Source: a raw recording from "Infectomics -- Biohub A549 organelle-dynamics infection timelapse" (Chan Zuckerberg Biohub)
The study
Live A549 human lung adenocarcinoma cells were filmed on Mantis, a correlative label-free and light-sheet fluorescence microscope, under three conditions: uninfected, dengue virus (MOI 5) and Zika virus (MOI 5), with 81 fields per condition, one well each. The collection records organelle dynamics over time with and without virus.

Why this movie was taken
It is one field of the Zika well (B4), not chosen for what it shows, so it may be uneventful. Left panel: fluorescence, green = CAAX-mScarlet (plasma membrane), magenta = H2B-IFP (nucleus). Right panel: label-free phase of the same field, one plane. No channel reports which cells are infected. There are 11 frames, 120 min apart, from 5 h to 25 h after infection (taking the archive's 'hours post perturbation' as the first frame); virus was added before filming began. Scale 0.260 µm per pixel. Fluorescence is a projection that may not span the cells' whole depth, shown at gamma 0.7 with fixed contrast; the brightest parts can saturate. Bleaching, drift and focus were not corrected. Fields of one well can overlap and are not independent replicates.

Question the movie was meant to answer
Do cell shape, plasma membrane, nuclei and cell number change between 5 h and 25 h after Zika virus was added, and if so, how and when?

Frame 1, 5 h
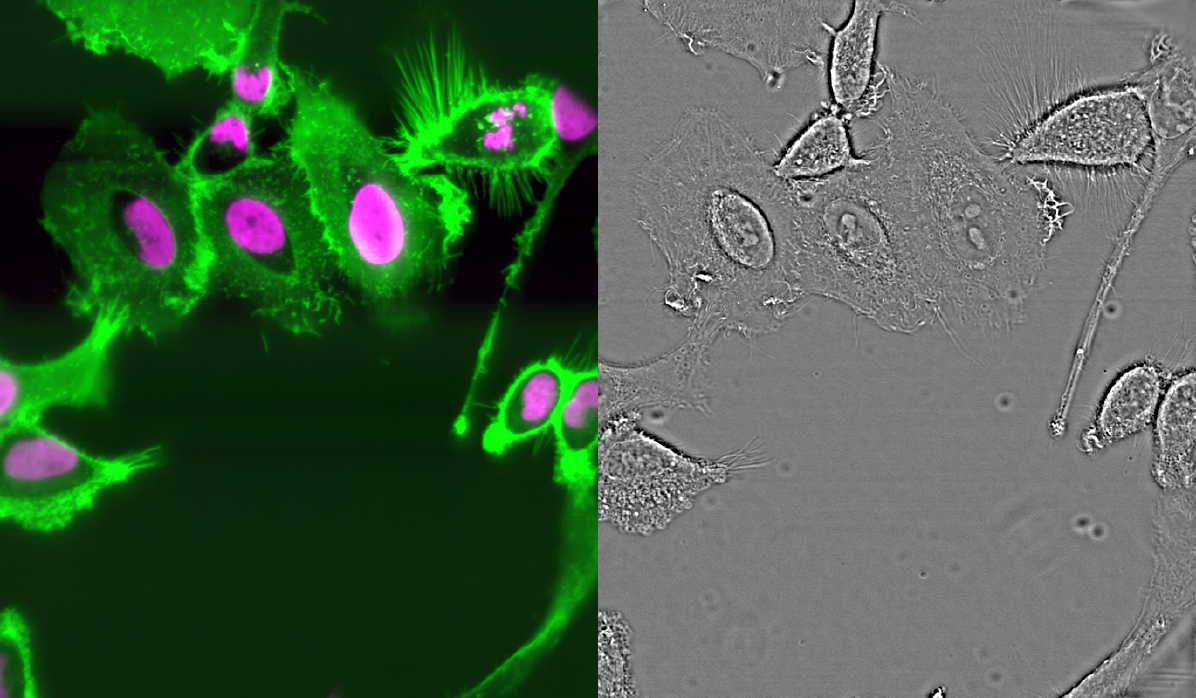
A549 cells are flat, motile lung carcinoma cells that spread, migrate and divide on the substrate. CAAX-mScarlet, held in the membrane by a lipid anchor, outlines their plasma membrane and protrusions, while H2B-IFP reports chromatin. Zika virus enters by endocytosis, and its RNA is translated and copied on remodelled ER in the cytoplasm. In other work, 5 h is early in that cycle, with progeny release and overt cell damage generally coming later. The movie asks whether shape, membrane, nuclei or cell number then change, though nothing here shows which cells are infected.

The culture is sparse and looks mostly healthy. Three well-spread neighbours have intact nuclei, clear nucleoli in phase, and membrane studded with short microvillus-like projections; in one of them H2B leaves a crescent of its CAAX-free oval empty. Another cell has pulled in its edges, leaving a fan of retraction fibres still attached to the substrate, and its chromatin shows as irregular clumps with membrane puncta among them. It may be in mitosis or a dying cell, but a tall, retracted cell can also lift part of an intact nucleus out of the imaged depth. The same caution applies to compact cells beside the flat group, whose H2B is cut off inside a larger dark oval. Two compact cells lying together may be recent daughters. A long, thin process resembles the trailing tail of a migrating cell. None of this variety can yet be attributed to Zika.

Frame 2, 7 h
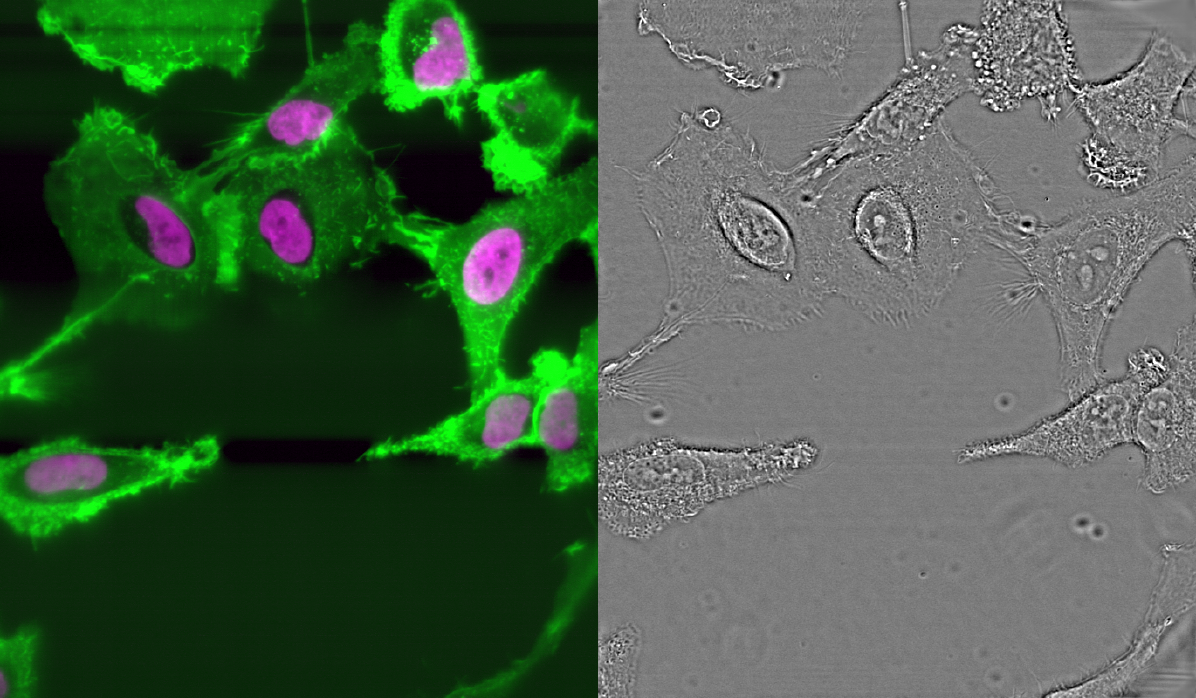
The cells are still migrating and respreading, with little sign of a shared injury. The neighbour with the brightest H2B signal has probably crawled away from the flat group, about 32 µm in 2 h; its intact, oval nucleus now sits in a branched cell whose long arm reaches the compact pair. That pair has flattened and its nuclei look broader, and one cell extends a tapered protrusion, as expected of cells re-adhering after division, though no division was seen. Their paler H2B is not specific to them, because nearly every nucleus has dimmed since 5 h, so bleaching probably contributes. The long process is gone, probably withdrawn or carried off as its cell moved.

One of the two remaining flat cells has H2B in only part of a sharply outlined phase oval, as at 5 h, so its nucleus may be tilted or bulging partly out of the imaged depth. No cell now shows the scattered chromatin clumps. That cell may have become the rounded, blebby one with an indented nucleus and nearby membrane puncta, or the ruffling one with very faint H2B; a 2 h gap cannot settle which, or whether it divided. Blebs and ruffles accompany ordinary motility as well as stress, so they do not indicate Zika infection. No clear cell death is visible.

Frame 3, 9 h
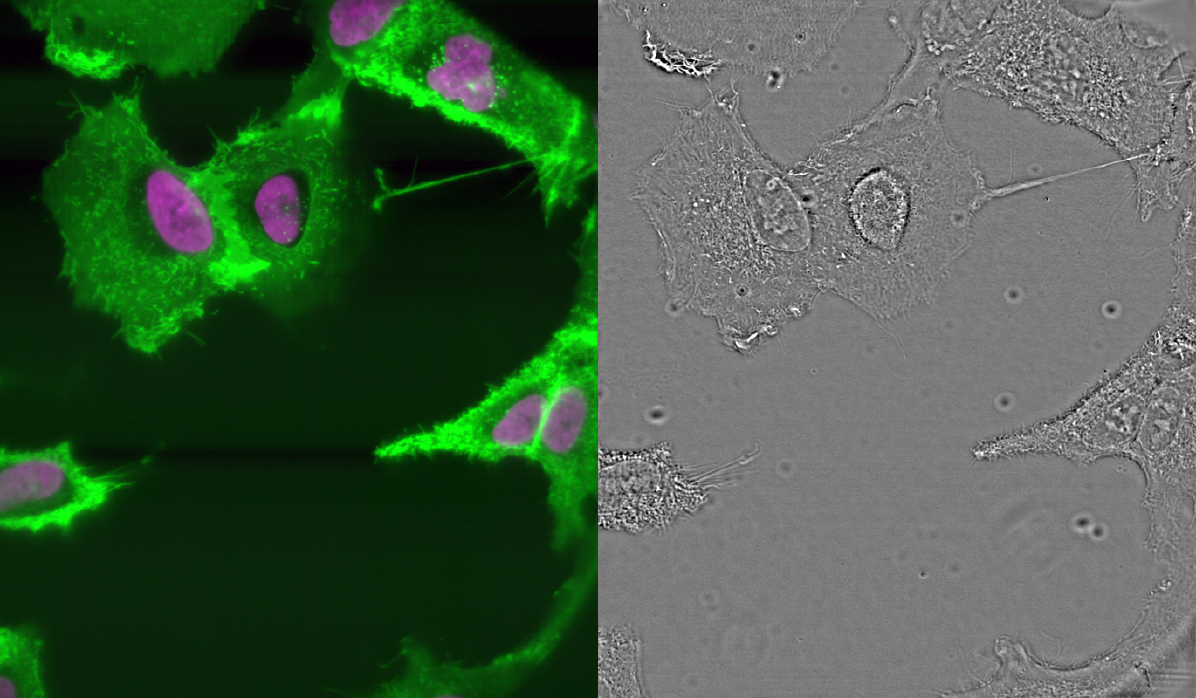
Migration still dominates, and one suspect cell has recovered. The rounded, blebby cell probably flattened into the broad cell beside the upper group: it has the same position, indented nucleus and nearby membrane puncta. Respreading argues against its dying, and the nucleus, now more deeply lobed, could reflect an earlier faulty division. That remains a guess, since lobed nuclei also occur in uninfected cancer cells.

The bright-H2B cell has left the open area, probably past the field edge. A thin, branched membrane strand now runs from the lobed cell's side toward the flat pair, probably a retraction fibre or tether left by a moving cell. The elongated cell on the opposite side has withdrawn its long process, leaving fine fibres as its nucleus moved about 8 µm away.

The flat pair's nuclei have changed in opposite ways. The cell whose H2B was partial at 7 h now fills its oval: its H2B area has grown from about 180 to 300 µm² and its total signal by about 70%, while its sharp phase rim has faded. Chromatin cannot be made that fast, so its nucleus probably flattened back into the imaged depth. Its partner lost about 30% of its H2B signal as its phase rim stayed sharp and granular. Nuclear tilt or bulging fits both, so neither is a Zika effect. No death is visible.

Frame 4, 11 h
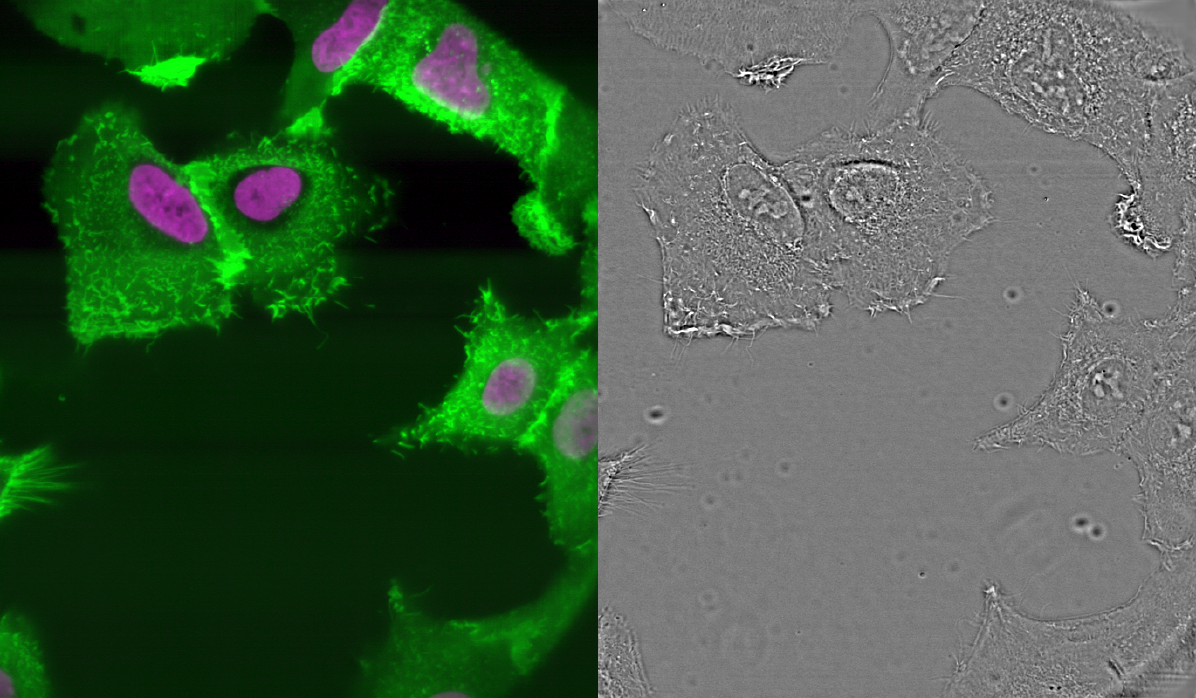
The cells are still spreading and migrating, and two suspect nuclei look more normal. The compact pair has flattened and moved apart, its nuclei going from about 11 to 20 µm between centres, and the tapered cell is now polygonal with distinct nucleoli. This fits daughters re-adhering after division, though it could also be ordinary spreading.

The lobed nucleus is smoother, with only shallow indentations and fewer membrane puncta over it, probably because spreading has tensioned and flattened it; this weakens the earlier guess of a faulty division. Its cell's strand is gone, and a densely ruffled lobe now projects from the cell's border region.

In the flat pair, the nucleus with the granular rim has turned and looks less granular, favouring tilt or focus over progressive viral damage. The elongated cell has crawled mostly out of view, trailing a fan of retraction fibres, so its absence is not death. No shared Zika effect is evident at 11 h.

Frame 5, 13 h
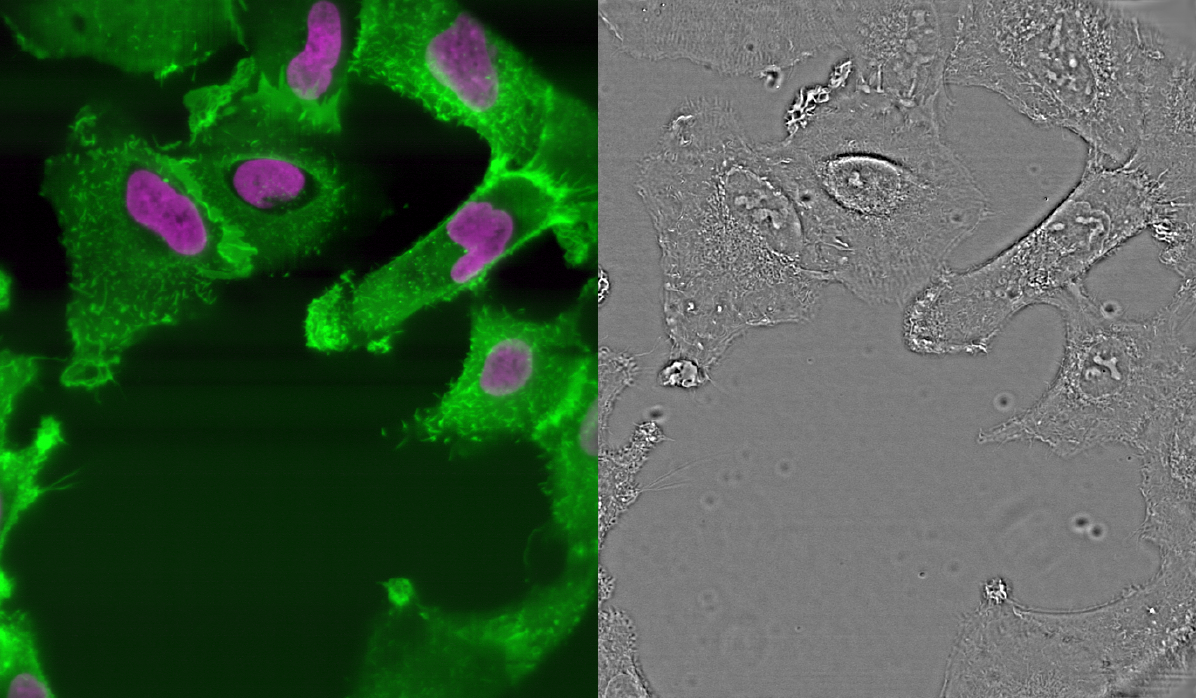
Migration dominates this interval: an elongated cell has pushed into the gap, led by a densely ruffled front. The ruffled lobe seen at 11 h was probably this cell's leading edge; if so, it advanced about 60 µm in 2 h. Its chromatin is intact but deeply cleft, with one narrow lobe, perhaps shaped by squeezing or by a pre-existing nuclear defect. Its H2B is only about half as bright as that of the bright cell last seen at 7 h, more than general dimming explains, so it is probably a different cell.

The upper cell's nucleus has also become long and bent, as its spiky edge meets the flat pair. One flat cell has narrowed its lower side to a ruffled tip; its partner shows fewer surface projections and a notch in H2B beside membrane puncta, although phase still shows it broadly spread.

Ruffled tips now appear on several cells, probably reflecting active actin remodelling. Without an infection marker this cannot be assigned to Zika. No death or division is visible, and the newcomer reflects immigration.

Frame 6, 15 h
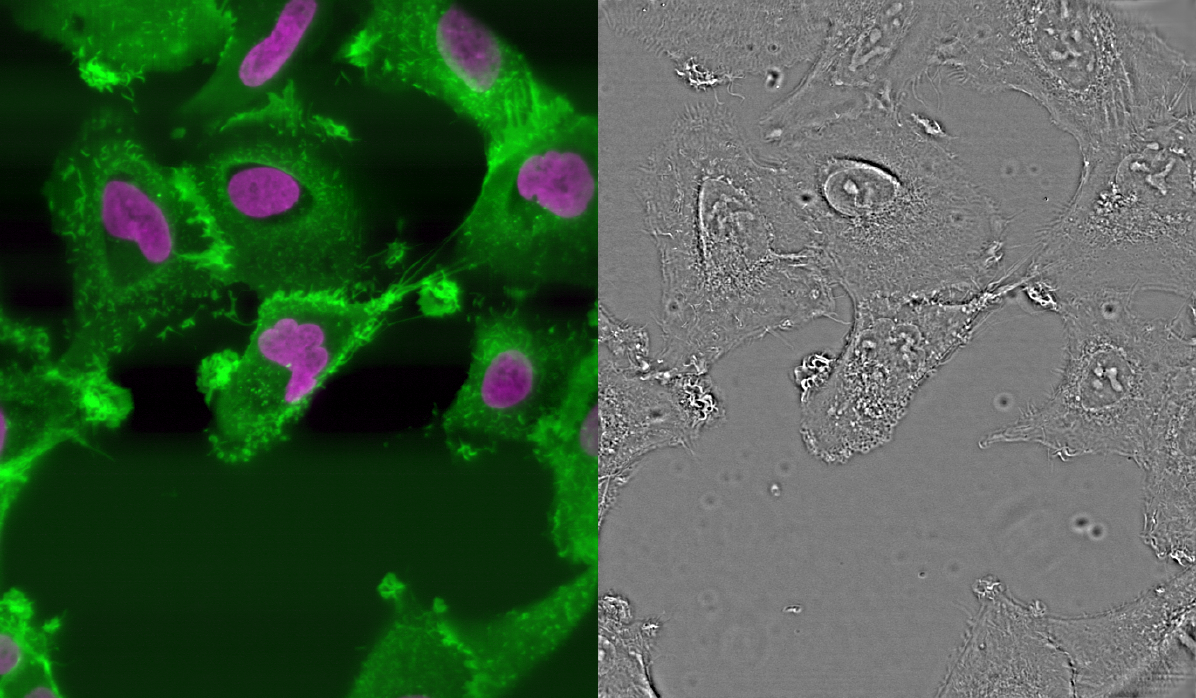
Migration still dominates: the elongated cell's nucleus has travelled about 55 µm in 2 h, and its rear is still tethered by a tail and retraction fibres to the cells it left. Ruffled membrane masses lie beside its body and tail. Its nucleus keeps the narrow forward-pointing lobe but is now cleft into several more lobes. Because it deepened in open space, squeezing alone looks less likely; a pre-existing nuclear defect or uneven cytoskeletal pulling is more plausible. In other A549 work, Zika replication vesicles gather on one side of the nucleus as infection progresses [PMC13288479], but nothing here links this cell to infection. CAAX puncta beside the narrow lobe are probably endocytic membrane.

In the flat pair, the H2B notch has gone and the nucleus is smooth and oval, so the notch was transient or optical, not progressive damage. The upper cell's nucleus has straightened as its spiky edge withdrew. Another nucleus now occupies the position behind the migrating cell, most likely by immigration. No death or division is visible.

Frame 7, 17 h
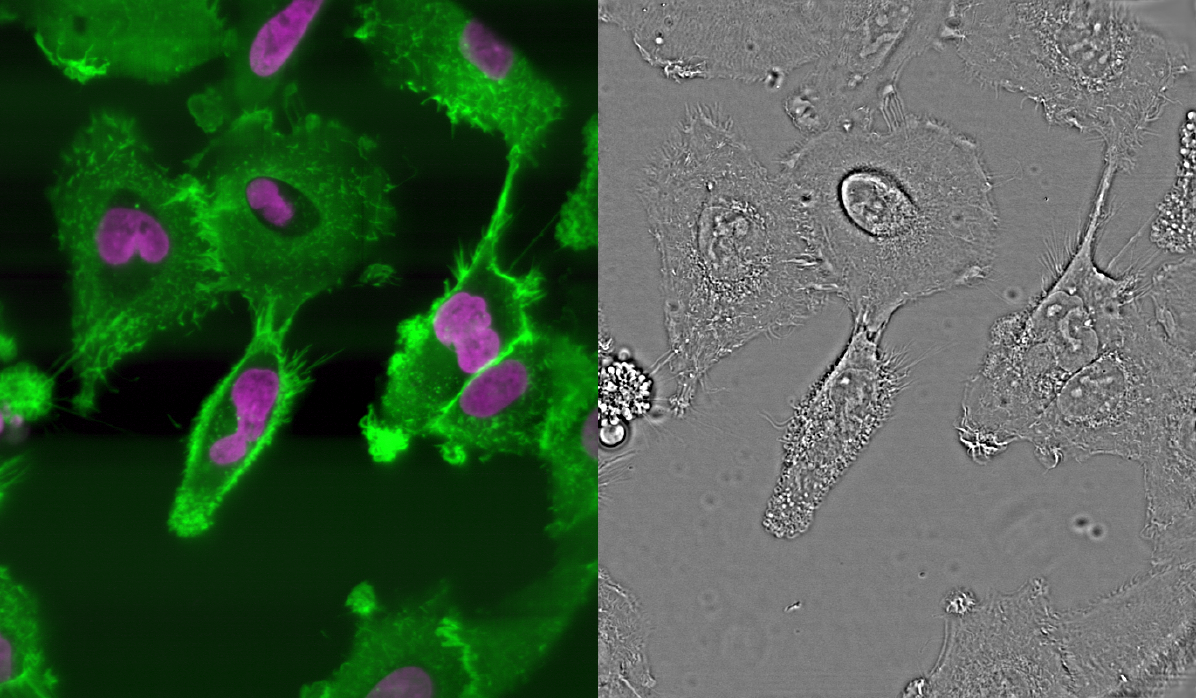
The flat pair's nuclei look altered, but probably more in height than in content. In one cell, H2B now fills only about half of a CAAX-free oval that phase still outlines sharply; at 15 h it nearly filled it. Its H2B total has fallen about 60% and the remainder is dimmer, whereas chromatin squeezed aside would keep its total and brighten. The nucleus has therefore probably tilted or bulged partly out of the imaged depth, as its partner's seemed to do at 5 to 7 h. In A549 cells Zika replication vesicles can cluster on one side of the nucleus [PMC13288479], but nothing here shows such a zone. The partner's nucleus has become kidney-shaped.

At the field edge, a spread, ruffled cell has probably rounded into a cluster of granular blebs, with faint H2B beside it. This is the first good candidate for cell death, although mitotic rounding is not excluded.

Migration continues: the cleft-nucleus cell has narrowed, its nucleus now dumbbell-shaped, and a second lobed-nucleus cell has probably travelled about 47 µm, trailing a long tail and meeting a neighbour that has an intact, oval nucleus. A further cell lies just beyond that neighbour, partly outside the field. Infection remains unproven in all of them.

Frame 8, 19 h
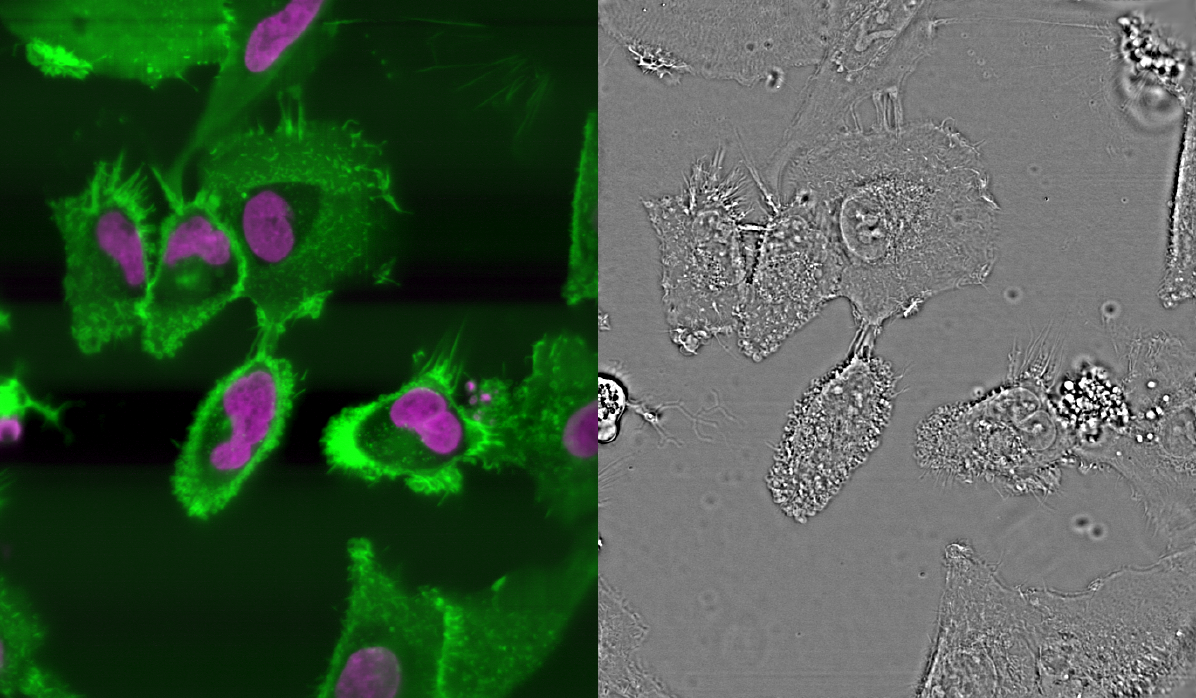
One cell has probably divided and others seem to be dying. Where the kidney-nucleus cell of the flat pair lay, two smaller cells now sit side by side with separate nuclei, their edges pulled in to retraction fibres. Each nucleus carries roughly 40 to 50% of the H2B the single nucleus held at 9 to 13 h, which fits daughters respreading after mitosis; mitosis itself fell between frames, so immigration is not excluded. One nucleus curves around a CAAX patch, probably membrane gathered near the centrosome.

The partner's H2B again fills a smooth oval, with nearly twice its 17 h total, and its sharp phase outline has softened. Chromatin cannot be lost and remade in 4 h, so nuclear tilt or height explains the change better than a replication zone.

Beside the lobed-nucleus cell, the neighbour's oval nucleus is replaced by small H2B bodies and refractile blebs, suggesting apoptosis within 2 h; the cell beyond it is still present at the field edge. The other edge cell is now a compact, refractile body with dense H2B and thin branched processes. Near the upper edge a spread cell has vanished, leaving retraction fibres and a refractile cluster nearby, so it rounded up, detached or died. The lobed-nucleus cell has lost its long tail and contracted.

In other A549 work, Zika-induced apoptosis by 24 h was undetected or limited to about 10% of infected cells, depending on strain [PMC6912272], so background death or light damage must also be considered.

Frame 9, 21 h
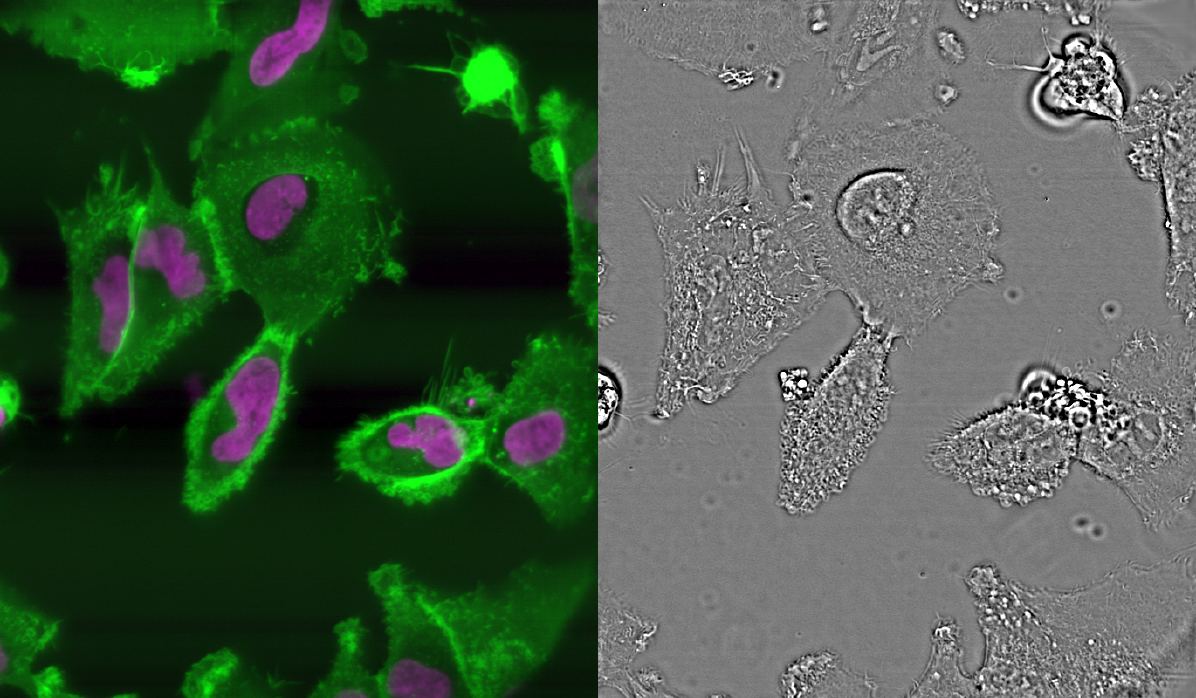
The putative daughters are respreading and adhering to each other: their retraction fibres are fewer, their nuclei have broadened, and a bright, straight CAAX line marks where their membranes meet or overlap. Both nuclei are irregular, one clearly lobed, and the CAAX patch has gone. This fits an uneven recovery after division, but does not prove one.

The flat partner's H2B has a small notch again beneath a sharp phase rim, with its total nearly unchanged and the cell broadly spread. Fluctuating nuclear height or tilt is plausible; Zika remodelling is unproven.

An intact oval nucleus now lies beside the lobed-nucleus cell. It most likely belongs to the cell that was at the field edge at 19 h and has moved about 12 µm inward, because the refractile blebs and an H2B body remain where the earlier neighbour broke up. That neighbour's death therefore stays the better reading, although drifting debris is possible. A few refractile blebs also sit on the elongated cell below the flat partner.

A compact, strongly CAAX-positive cell without discernible H2B stands near the upper edge, trailing thin fibres, close to the refractile cluster seen at 19 h. It is probably dying or detaching, though saturation or limited imaging depth could hide its nucleus. Most other cells remain attached, so any damage is not shared.

